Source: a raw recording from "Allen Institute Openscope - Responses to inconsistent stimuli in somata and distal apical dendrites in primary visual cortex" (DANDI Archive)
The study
Head-fixed mice on a running disc were habituated over days to consistent visual sequences (Gabor images, and squares flowing in one direction). Occasional inconsistent events were then introduced over three or more imaging sessions. Each mouse was imaged in one plane: cell bodies or distal apical dendrites of layer 2/3 or layer 5 pyramidal neurons. The study asks how these compartments respond to pattern violations and whether this changes with experience.

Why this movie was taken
It is one of many recordings, not chosen for what it shows, and may be uneventful. Session 2 of 3 deposited for awake male mouse 411771 (Rbp4-Cre_KL100;Camk2a-tTA;Ai93, 83 days old). One panel: GCaMP6f fluorescence (brighter when calcium rises) in layer 5 pyramidal cell bodies, 375 µm deep; 0.781 µm per pixel, field about 389 by 386 µm. Squares flow leftward (temporal to nasal) at 50 degrees/s throughout; from 13.8 to 15.8 s, 25% reverse direction. Recorded running velocity is 0 cm/s throughout; mean pupil diameter is 0.30 to 0.42 mm. The clip is a 47.58 s excerpt of 160 frames, about 0.3 s apart, each averaging 9 raw frames, so faster changes are blurred. Motion-corrected by the authors, lightly smoothed, fixed contrast; it may be rotated or mirrored. No bleaching correction.

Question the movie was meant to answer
Does fluorescence of layer 5 cell bodies change over time, in which cells, and does any change relate to the inconsistent flow?

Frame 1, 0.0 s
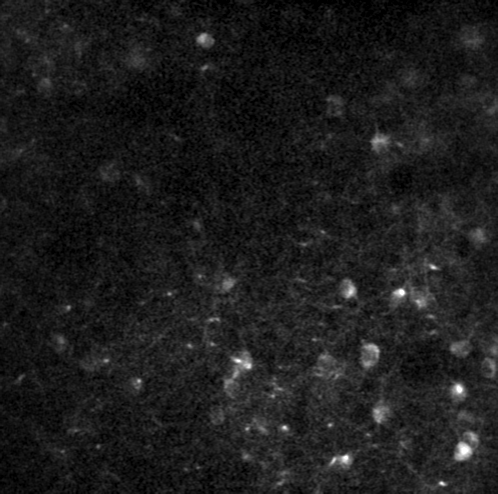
These are layer 5 pyramidal neurons of the visual cortex, which integrate input on their basal dendrites with feedback arriving on apical tufts near the surface, and send output to other cortical areas and subcortical targets. When such a cell spikes, voltage-gated channels admit calcium, which binds GCaMP6f; fluorescence typically rises within tens of milliseconds and decays over several hundred, so each frame reports recent spiking rather than single spikes. The experiment asks whether these somata register a violation when a quarter of the learned leftward-flowing squares briefly reverse. The mouse is stationary, so running cannot drive changes here, though arousal still could.

At this moment, regular flow is under way, and a few dozen somata stand out from dim neuropil, clustered unevenly across the plane. Several show a cytoplasmic ring around a dark nucleus, as expected when the indicator stays out of the nucleus. A few are brighter and filled, which could mean recent firing, high expression, indicator in the nucleus or a section missing the nucleus; one frame cannot separate these. The small bright spots and short strands between somata are probably dendrites or axons crossing the plane. Dim or invisible cells may simply be quiet, so this frame serves as the baseline.

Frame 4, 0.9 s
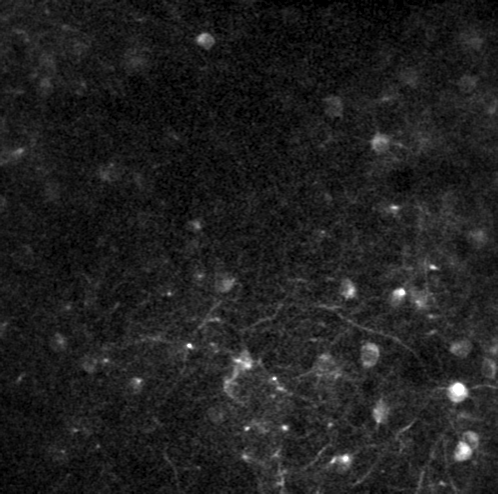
One layer 5 neuron probably fires a burst during ordinary flow, well before any reversal, while most somata stay near baseline. Its soma, at the edge of the dense cluster, barely changes until 0.6 s, then brightens sharply within one 0.3 s frame as several dendrites light up around it. The longest, roughly 100 µm, runs from near the soma toward the cluster, and others fan out on further sides. This radial layout suggests one cell's own basal or oblique dendrites, filling with calcium as backpropagating action potentials open dendritic calcium channels, as recorded in layer 5 basal dendrites in slices [PMC5504123].

In the same frame a second, fainter set of neurites spreads from a compact bright spot inside the cluster. It has no visible soma, so its parent cell may lie above or below this plane, and some of the strands could be axons. Sudden appearance fits calcium entry, not growth, and the steady bright somata keep their outlines, so axial movement is a less likely explanation.

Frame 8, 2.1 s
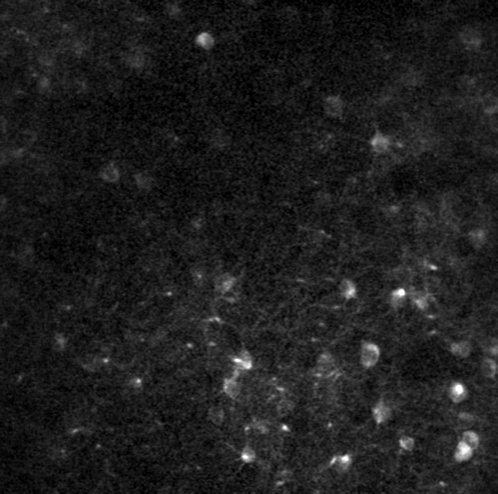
The firing soma at the edge of the cluster is recovering. It stays bright at 1.2 s, then dims stepwise to 2.1 s with a bright patch remaining, as expected if spiking slowed or stopped while pumps and exchangers cleared calcium and GCaMP6f released it. Its dendrites are almost lost by 1.2 s; in awake visual cortex, layer 5 calcium signals also decay faster in dendrites than in somata [PMC6974354].

Other neurons then fire in turn under the same steady flow. At 1.5 s a soma in the cluster brightens while branches spread from it in several directions, and a separate forked neurite lights up away from the cluster; both fade over the next two frames. By 2.1 s one small soma, faint until 1.8 s, is distinct, and another, climbing since 1.2 s, becomes brighter and rounder. Most somata hold steady, so activity looks sparse and staggered.

The neurites of 0.9 s and 1.5 s are different sets, each tied to its own bright centre while steady cells keep their outlines. That is what calcium entering one cell after another should look like, and it is hard to produce by moving the whole plane.

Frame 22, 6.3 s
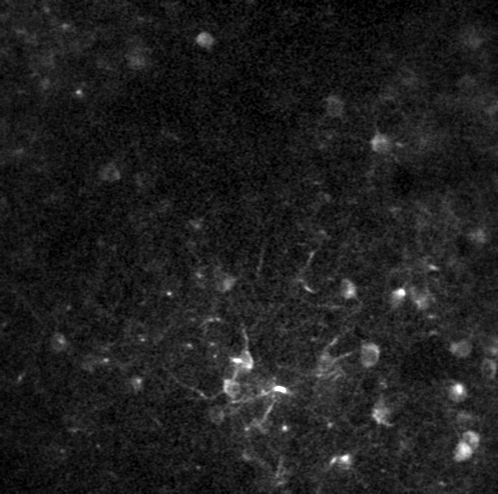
One neuron in the cluster fires repeatedly, and then a neighbouring arbor takes over at 6.0 to 6.3 s, all under ordinary flow, so none of this owes anything to the reversal. The cluster soma that brightened at 1.5 s lights up again at 3.3 s and most strongly at 4.5 s, each time with the same branches, so these are repeated bursts filling one cell's dendrites. Of the two cells seen at 2.1 s, the small one fades by 2.7 s, while the rounder one dips and recovers brightness at 3.0 to 3.3 s. A blurred soma far from the cluster peaks at 3.9 s and decays slowly, and a ring-shaped soma below the cluster is bright from 5.1 to 5.7 s.

At 6.0 s a short segment that was a faint spot becomes intense, with branches radiating from it past several neighbouring somata, and all strengthen at 6.3 s. They converge on the segment, so they probably belong to one cell whose soma is out of plane, rather than to each soma they pass. A spike burst or a local dendritic spike would fit. One soma beside it also becomes a sharp ring at 6.3 s, so at least two cells are active together; shared input could recruit them, but one event cannot show a cause.

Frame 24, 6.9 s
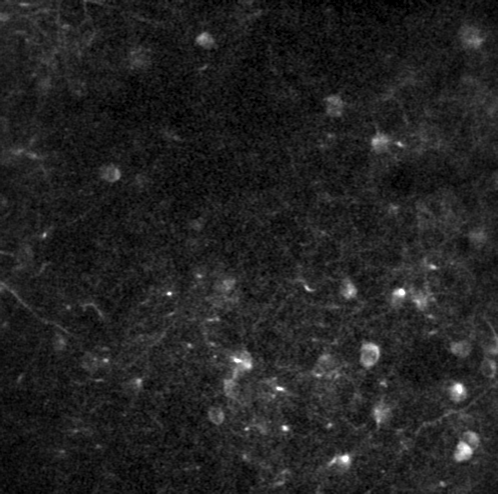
The clustered arbor's event ends quickly, and a broader set of cells and neurites becomes active, still under ordinary flow. By 6.6 s the dendrites around the cluster are essentially gone and the ring-shaped soma has dimmed, while the short intense segment is still bright and fades only by 6.9 s. Such uneven decay fits calcium clearing faster from thin branches, which have a high surface-to-volume ratio, than from thicker compartments.

At 6.9 s many structures brighten in one frame, more than in any earlier frame: several widely separated somata, including the large ring-shaped cell beside the cluster, two neurites of roughly 70 µm or more at opposite edges of the field, and a fine mesh in one corner. None of the neurites leads clearly to a brightened soma. The steady bright somata keep their outlines, so a brief network event, through shared input or arousal, explains this better than axial movement. A curved segment near the cluster is bright at 6.0 to 6.3 s, dim at 6.6 s and bright again at 6.9 s, as a thin dendrite with fast clearance could do in two bursts, although a small focus shift there cannot be excluded.

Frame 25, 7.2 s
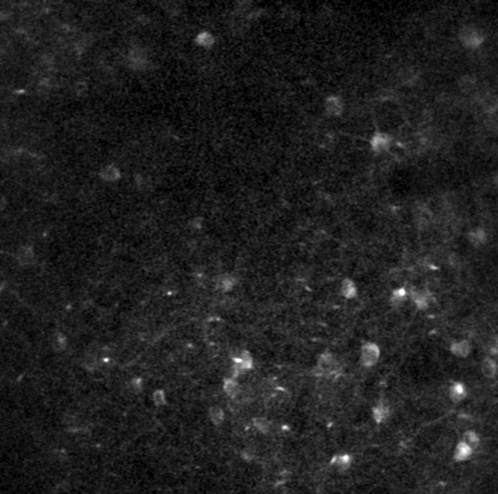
One small layer 5 neuron, to one side of the main cluster, probably fires under the unchanged flow. It is not distinguishable at 6.9 s, but at 7.2 s a clear cytoplasmic ring surrounds a dark nucleus, as expected when calcium rises in a cell whose nucleus excludes the indicator. The same soma brightened more weakly at 1.2 s and at 5.4 to 5.7 s, so repeated bursts are more likely than a cell drifting into the plane. The neuron beside a round dark gap, probably a blood vessel, shows thin processes around a soma that hardly changes in brightness; weak dendritic calcium entry is possible but not secure.

The broad event of 6.9 s is already ending. The long neurite at one edge and the corner mesh have nearly gone, and the neurite at the opposite edge is fainter, as expected when calcium clears from thin processes within a few hundred milliseconds. A few faint cells change outline in this frame, so slight axial movement may add to the fading, but the steadily bright somata do not shift with it.

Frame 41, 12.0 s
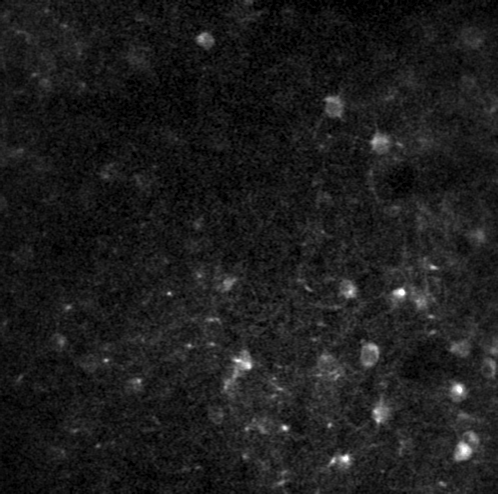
Separate layer 5 cells and dendritic arbors take turns firing under the unchanged flow, still before the reversal. A soma near the opposite edge flares at 7.5 s. At 7.8 s branches radiate from a bright spot to one side of the cluster, at 8.4 s a star-shaped arbor lights up well away from it, and at 9.3 s a short thick segment flares with its own branches. Each fades within about one to three frames. They have bright centres but no clear soma, so they are probably trunks and proximal dendrites of cells lying out of plane. After a quieter second, one clustered soma fills strongly at 10.8 s and fine neurites appear around it, then it dims by 11.1 s.

At 12.0 s a neuron well away from the cluster, dim through 11.7 s, brightens with an angular outline and a faint process leading off, as expected if calcium rises in soma and proximal dendrite. A thin arc beside the probable blood vessel appears in the same frame; it may be a dendrite, but it does not clearly join this cell.

The ringed neuron of 7.2 s is largely gone by 8.1 s and returns faintly at 8.7 s. Most bright somata hold steady, so their brightness probably reflects expression or sustained firing more than bursts.

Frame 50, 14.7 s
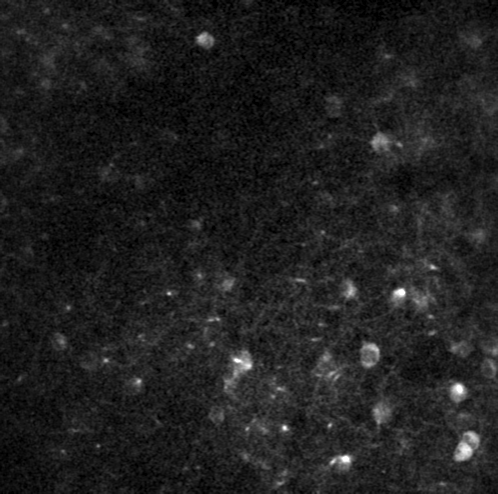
The neuron beside the probable blood vessel fires strongly at 13.2 s, about half a second before the reversal, so the violation cannot have caused it. Its soma is steady through 12.9 s, then brightens abruptly along with several radiating dendrites, while neighbouring somata hardly change. This is a clear case of calcium entering soma and proximal dendrites together, probably during a burst. By 13.8 s the signal has largely fallen, and by 14.7 s the soma is near its earlier level. A thin neurite leading toward the cluster also shows at 13.2 s, but it does not visibly join this cell.

A soma in the cluster had fired just before, at 12.3 s, with short processes, and was back near its usual level by 12.6 s; the curved segment nearby flared in the same frame. The neuron that brightened at 12.0 s fades by 12.6 s.

Almost a second into the reversal, no widespread somatic response is evident. The upper cell of one touching pair, flat through 13.8 s, becomes brighter from 14.4 s and more so at 14.7 s. The change is still modest and could be chance or an early response, and its neighbours do not share it.

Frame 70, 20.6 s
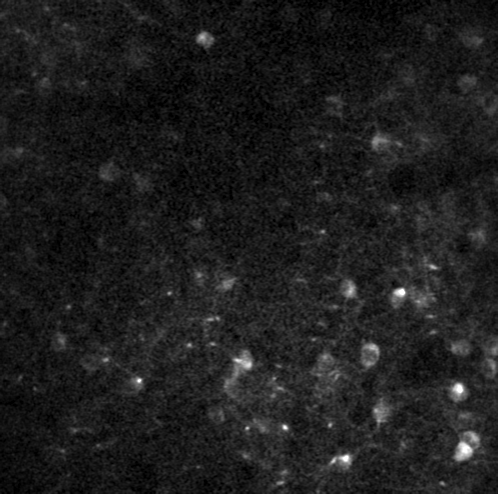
The upper neuron of the touching pair fires during the reversal, and several other cells follow before it ends. Its soma, rising since 14.4 s, peaks at 15.0 s at about twice its resting signal, its nucleus staying dark, then declines through 15.9 s. The rise starts about half a second after squares began to reverse, so it is the best candidate for a violation response so far, although it fires again at 19.2 s under restored flow. At 15.3 s a few small somata far from the cluster brighten together.

At 15.6 s a compact, intense segment lights up with thin processes radiating from it, one descending toward the main cluster; another forked neurite appears at the edge of the field and a clustered soma brightens. The segment may be an apical trunk giving off obliques, its soma out of plane. A spike burst or local dendritic spike would both fit. The number of active structures stays within the range seen under ordinary flow, so the population as a whole does not respond visibly.

Activity continues after the flow is restored. The vessel-side neuron brightens at 16.5 s, and an arbor in the cluster lights up at 18.9 s, spreads strongly by about 19.5 s and is nearly gone a second later. Neighbouring somata stay steady, favouring calcium entry over movement.

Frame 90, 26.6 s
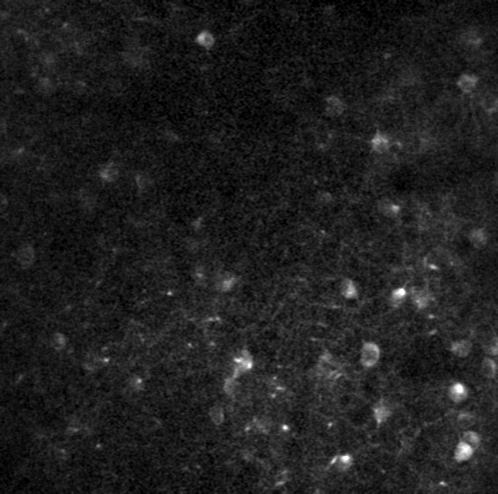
Layer 5 neurons keep firing at different times, 5 to 11 s after regular flow resumed, and some repeat earlier events. At 21.5 s a soma across the field brightens together with the small distant somata that accompanied it at 15.3 s, during the reversal, so this small group does not need the violation to fire together. A soma beyond the probable blood vessel, first bright near 20 s, flickers up repeatedly, peaking at 22.7 s and again by 26.6 s, which suggests recurrent input or internal state rather than one visual event.

At 22.1 s two arbors light up: one spreads from a bright centre on the far side of the cluster, the other is a short intense trunk with two branches that persists to 22.4 s. At 22.4 s branches also appear at the field edge near the touching pair.

At 24.5 s the edge neuron that fired at 0.9 s fires again, and its long dendrite toward the cluster and its other branches reappear in the same places. The repeat confirms that these neurites belong to this cell and light up by calcium entry. A soma near the opposite edge flares in the same frame and decays to a faint ring by 26.6 s, and a small arbor away from the cluster follows at 24.8 to 25.1 s.

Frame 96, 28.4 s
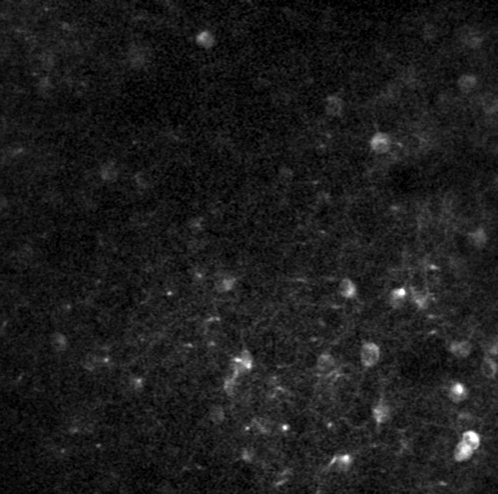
The upper neuron of the touching pair fires strongly at 28.1 s, about 12 s after regular flow resumed, so the reversal is an unlikely direct trigger. Its ring-shaped soma stays at its usual level through 27.8 s, then brightens within one frame as thin processes extend from it for tens of micrometres. By 28.4 s those processes are almost lost while the soma remains bright, its nucleus still darker. This fits a burst whose backpropagating spikes opened calcium channels in soma and dendrites, with thin branches clearing first. Neighbouring somata keep their outlines, so axial movement explains it poorly.

This transient is larger than the same cell's rise during the reversal, which peaked at 15.0 s at roughly two thirds of this size. A cell that bursts this strongly under regular flow could have fired in the reversal by chance, so the earlier coincidence stays suggestive only. The lower partner was already bright and changes little.

The soma beyond the vessel brightens once more at 27.5 s and then fades. Most other somata stay near baseline.

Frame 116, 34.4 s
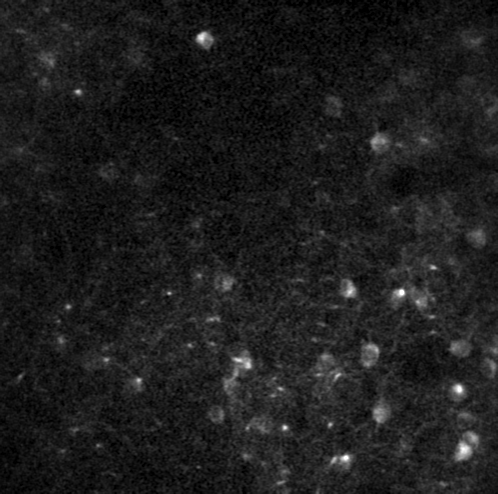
Dendritic arbors and somata fire in turn under constant flow, ending with the strongest dendritic event of the interval at 33.8 s. The upper neuron of the touching pair, back to a dim ring by 29.3 s, brightens strongly again at 31.4 s with dendrites reaching past neighbouring cells, and is dim by 32.3 s before a weaker rise at 33.2 s. Repetition about 3 s apart suggests recurrent input or internal state, though a local feature of the moving squares could also drive it. The lower partner stays bright throughout.

A dim soma not far from the vessel brightens at 29.3 s. At 30.2 s a thick process at the field edge and a trunk with a long ascending branch light up, and that second trunk flares again at 32.6 s. At 33.2 to 33.5 s the branched arbor last seen at 15.6 s returns with the same descending process, so it needs no reversal to fire. An isolated soma, steady until about 33 s, flares at 33.5 s with radiating processes and is partly recovered at 34.4 s.

At 33.8 s the trunk that lit at 22.1 s becomes intense, with two branches reaching tens of micrometres and separate segments further out; they fade by 34.4 s. A soma out of plane, firing a burst, would fit. Most somata stay steady.

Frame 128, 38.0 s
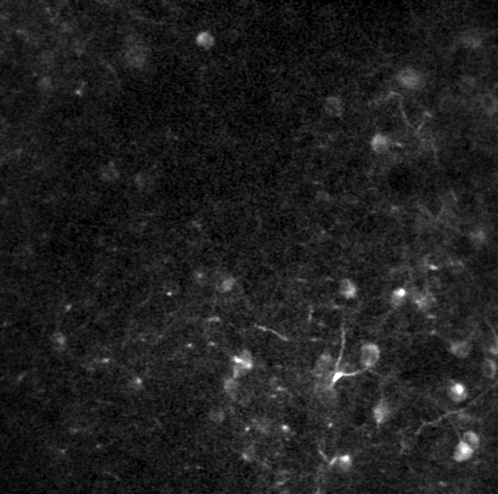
Dendrites in several places take up calcium together at 38.0 s, about 22 s after regular flow resumed, a second and a half after the edge neuron fired. That neuron bursts at 36.5 s for the third time: its soma brightens within one frame, the same dendrite of roughly 100 µm runs from it toward the cluster, and further branches fan out on other sides, then nearly all are lost by 36.8 s. The repeated pattern shows that one cell's arbor fills each time. Around it the layer stays mostly quiet while the isolated soma of 33.5 s finishes recovering.

At 38.0 s the cluster's short trunk, faint through 37.4 s, becomes intense again with two branches of roughly 35 to 40 µm and the same outlying segments as at 33.8 s. It is probably an apical trunk giving off obliques, its soma out of plane. A neurite roughly 70 µm long appears near the touching pair; it also lit at 6.9 s without this trunk, so it probably belongs to another cell. Branched processes light up beyond the vessel beside a blurred soma that also brightens, perhaps their parent.

Most neighbouring somata keep their outlines, so calcium entry explains the branches better than axial movement. Shared input or a brief arousal change could synchronise these cells, but the reversal is an unlikely direct trigger.

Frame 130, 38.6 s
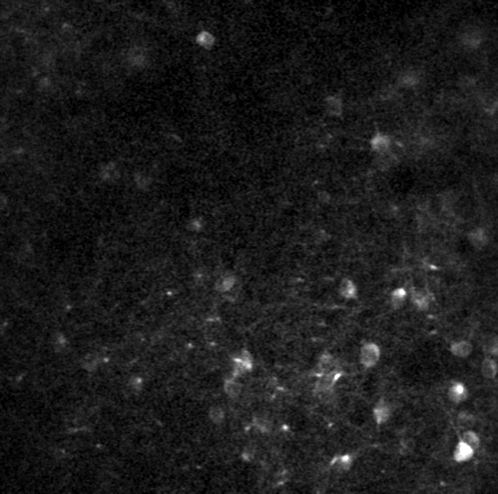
The lower neuron of the touching pair fires strongly at 38.3 s, some 22 s after regular flow resumed. Its already bright soma brightens further within one frame and thin dendrites emerge, one running roughly 40 µm. By 38.6 s that dendrite has faded while the soma stays bright, as expected if a burst drove calcium into both and the thin branch cleared first. My earlier note attributed this cell's steady brightness to expression or sustained firing; it now clearly adds a transient on top. The upper partner changes little, so the two neighbours can fire independently.

The dendritic event at 38.0 s is ending unevenly. The long neurite and the processes beyond the vessel are largely gone by 38.3 s, whereas the cluster's branches last until 38.6 s, leaving a shorter bright segment. Different calcium loads or geometry could explain this, but a small focus shift may contribute, because a faint ringed soma appears above the pair.

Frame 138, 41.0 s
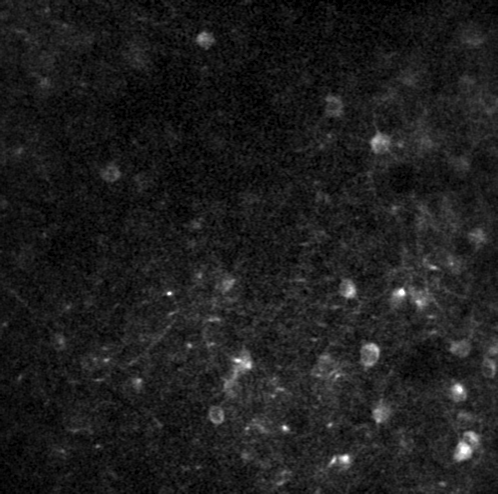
A clustered neuron and the upper cell of the touching pair both fire strongly at 39.2 s, just after the pair's lower cell. The clustered soma, steady until 38.6 s, begins to brighten at 38.9 s and peaks at 39.2 s with thin dendrites spreading from it for tens of micrometres, as expected when a burst backpropagates into its branches; these are gone by 39.5 s. The upper cell of the pair rises over the same two frames, with a process of its own, falls back by 39.8 s and fires a second time at 40.4 s. Its ring brightens around a dark nucleus, so this is its own calcium and not light from its neighbour. Meanwhile the lower cell returns toward the high level it kept before firing. The two therefore fire within about a second of each other here, though not in the same frame.

In the cluster, the intense trunk is gone by 38.9 s, ending the event that began at 38.0 s. The large ring-shaped soma brightens at 40.4 to 40.7 s, and the vessel-side neuron shows a thin lateral process with a small somatic rise at 40.7 s.

At 41.0 s a ringed soma below the cluster and another across the field brighten, and a neurite of roughly 50 µm appears; the steady somata keep their outlines, so joint firing is likely. Twenty-five seconds after the reversal, none of this points to it as a trigger.

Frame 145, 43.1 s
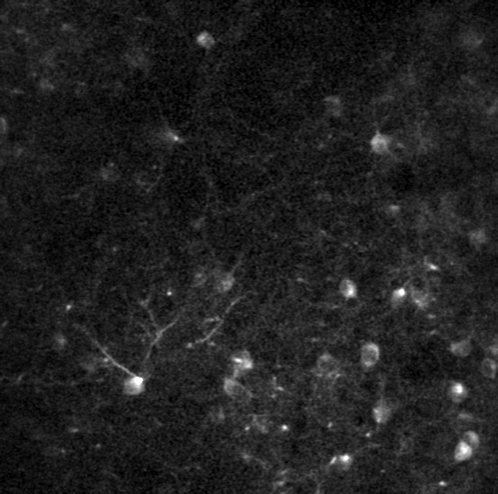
One layer 5 neuron, set apart from the main cluster, fires strongly at 43.1 s, some 27 s after regular flow resumed. Its soma stays small and modestly bright through 42.8 s, then fills within one frame as a dendrite lights up for nearly 60 µm and a second, forked branch appears above it. Neighbouring somata keep their outlines, so this is probably a burst whose backpropagating spikes carry calcium into the dendrites. A separate neurite nearby and a compact spot with radiating processes farther off brighten too, perhaps through shared input, but neither visibly joins this cell.

Before that, the activity of 41.0 s grew into a broader joint event at 41.3 s. The ringed soma below the cluster strengthens, the clustered neuron of 39.2 s fires again, and an arbor on the far side of the cluster lights up where one did at 22.1 s; a long neurite at the field edge returns where it showed at 6.9 s. Most of these fade by 41.9 s. Recurrence of the same branches marks them as calcium signals of particular cells. Activity then moves on, with branches beside the touching pair peaking at 41.6 s, the clustered neuron rising once more at 42.2 s, and another soma flashing at 42.5 s, so firing is partly joint and partly staggered under constant flow.

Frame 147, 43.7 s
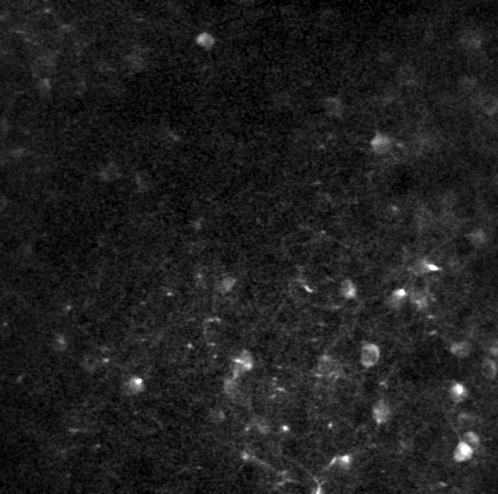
The neuron that fired at 43.1 s is recovering: its dendrites fade at 43.4 s while the soma stays bright, and by 43.7 s they are nearly gone and the soma has dimmed to a bright patch. The forked branch and the straight dendrite fade together, which supports their belonging to one cell. The compact spot with radiating processes is also largely lost by 43.4 s, consistent with a brief event of its own.

A different dendritic arbor then takes up calcium. At 43.4 s a trunk at the edge of the field brightens with branches spreading tens of micrometres toward the cluster; by 43.7 s the thin branches fade but the trunk stays bright. Its parent soma is probably outside the view, and a burst or local dendritic spike would fit.

Elsewhere, one short segment brightens stepwise and another becomes intense only at 43.7 s. Most somata hold steady, but a ringed soma in the cluster loses its outline, so slight axial movement may contribute.

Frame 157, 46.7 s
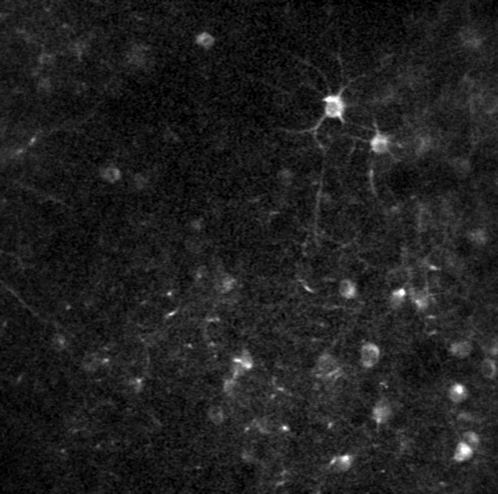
Two neighbouring layer 5 neurons fire nearly together between 46.1 and 46.7 s, about 31 s after regular flow resumed, so the reversal is an unlikely trigger. The vessel-side neuron starts first, brightening at 46.4 s and a little more at 46.7 s. The other soma, about 45 µm away, stays dim through 46.4 s, then brightens far more strongly within one frame, its nucleus still darker, as at least six dendrites light up, one traceable for roughly 100 µm. These are probably mostly basal dendrites, which spread within this plane, taking up calcium as a burst backpropagates. A bright process just below the vessel-side cell could belong to either neuron, because their arbors overlap. Both somata keep their positions, so axial movement cannot account for this.

Long neurites and a ringed soma across the field brighten too, suggesting shared input or a brief change in internal state, although most somata hold steady.

Beforehand, the edge arbor had largely cleared by 44.3 s. In the touching pair the lower cell fires at 44.9 s and the upper cell peaks at 45.2 s, so these neighbours are again active within a fraction of a second of each other. A clustered soma brightens briefly at 45.2 s and a small soma away from the cluster at 45.5 s.

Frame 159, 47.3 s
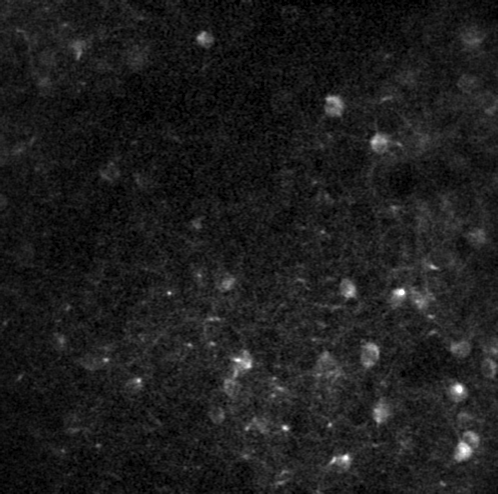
The two neurons that fired together recover, the more strongly active one from its dendritic tips inward. By 47.0 s its long dendrites are lost and only stubs near the soma remain, while the soma is nearly as bright as at its peak; by 47.3 s the stubs are nearly gone and the soma has dimmed substantially. This order fits faster calcium clearance from thinner branches, although their weaker signal would also sink into the background sooner. Its vessel-side neighbour, which rose first and less, recovers first: most of its added brightness and its new processes are gone by 47.0 s, and the short processes that remain are ones it shows at rest. A smaller calcium load, or a burst that ended earlier, would explain that.

The long neurites and ringed soma across the field fade as well, supporting a brief shared episode. A small soma far from the cluster brightens slightly with a short process, though a focus shift could contribute.

Over the excerpt, activity came in brief bursts of single cells and small groups before, during and after the reversal. With one reversal, no consistent population response is evident, but a weak or cell-specific one cannot be excluded.

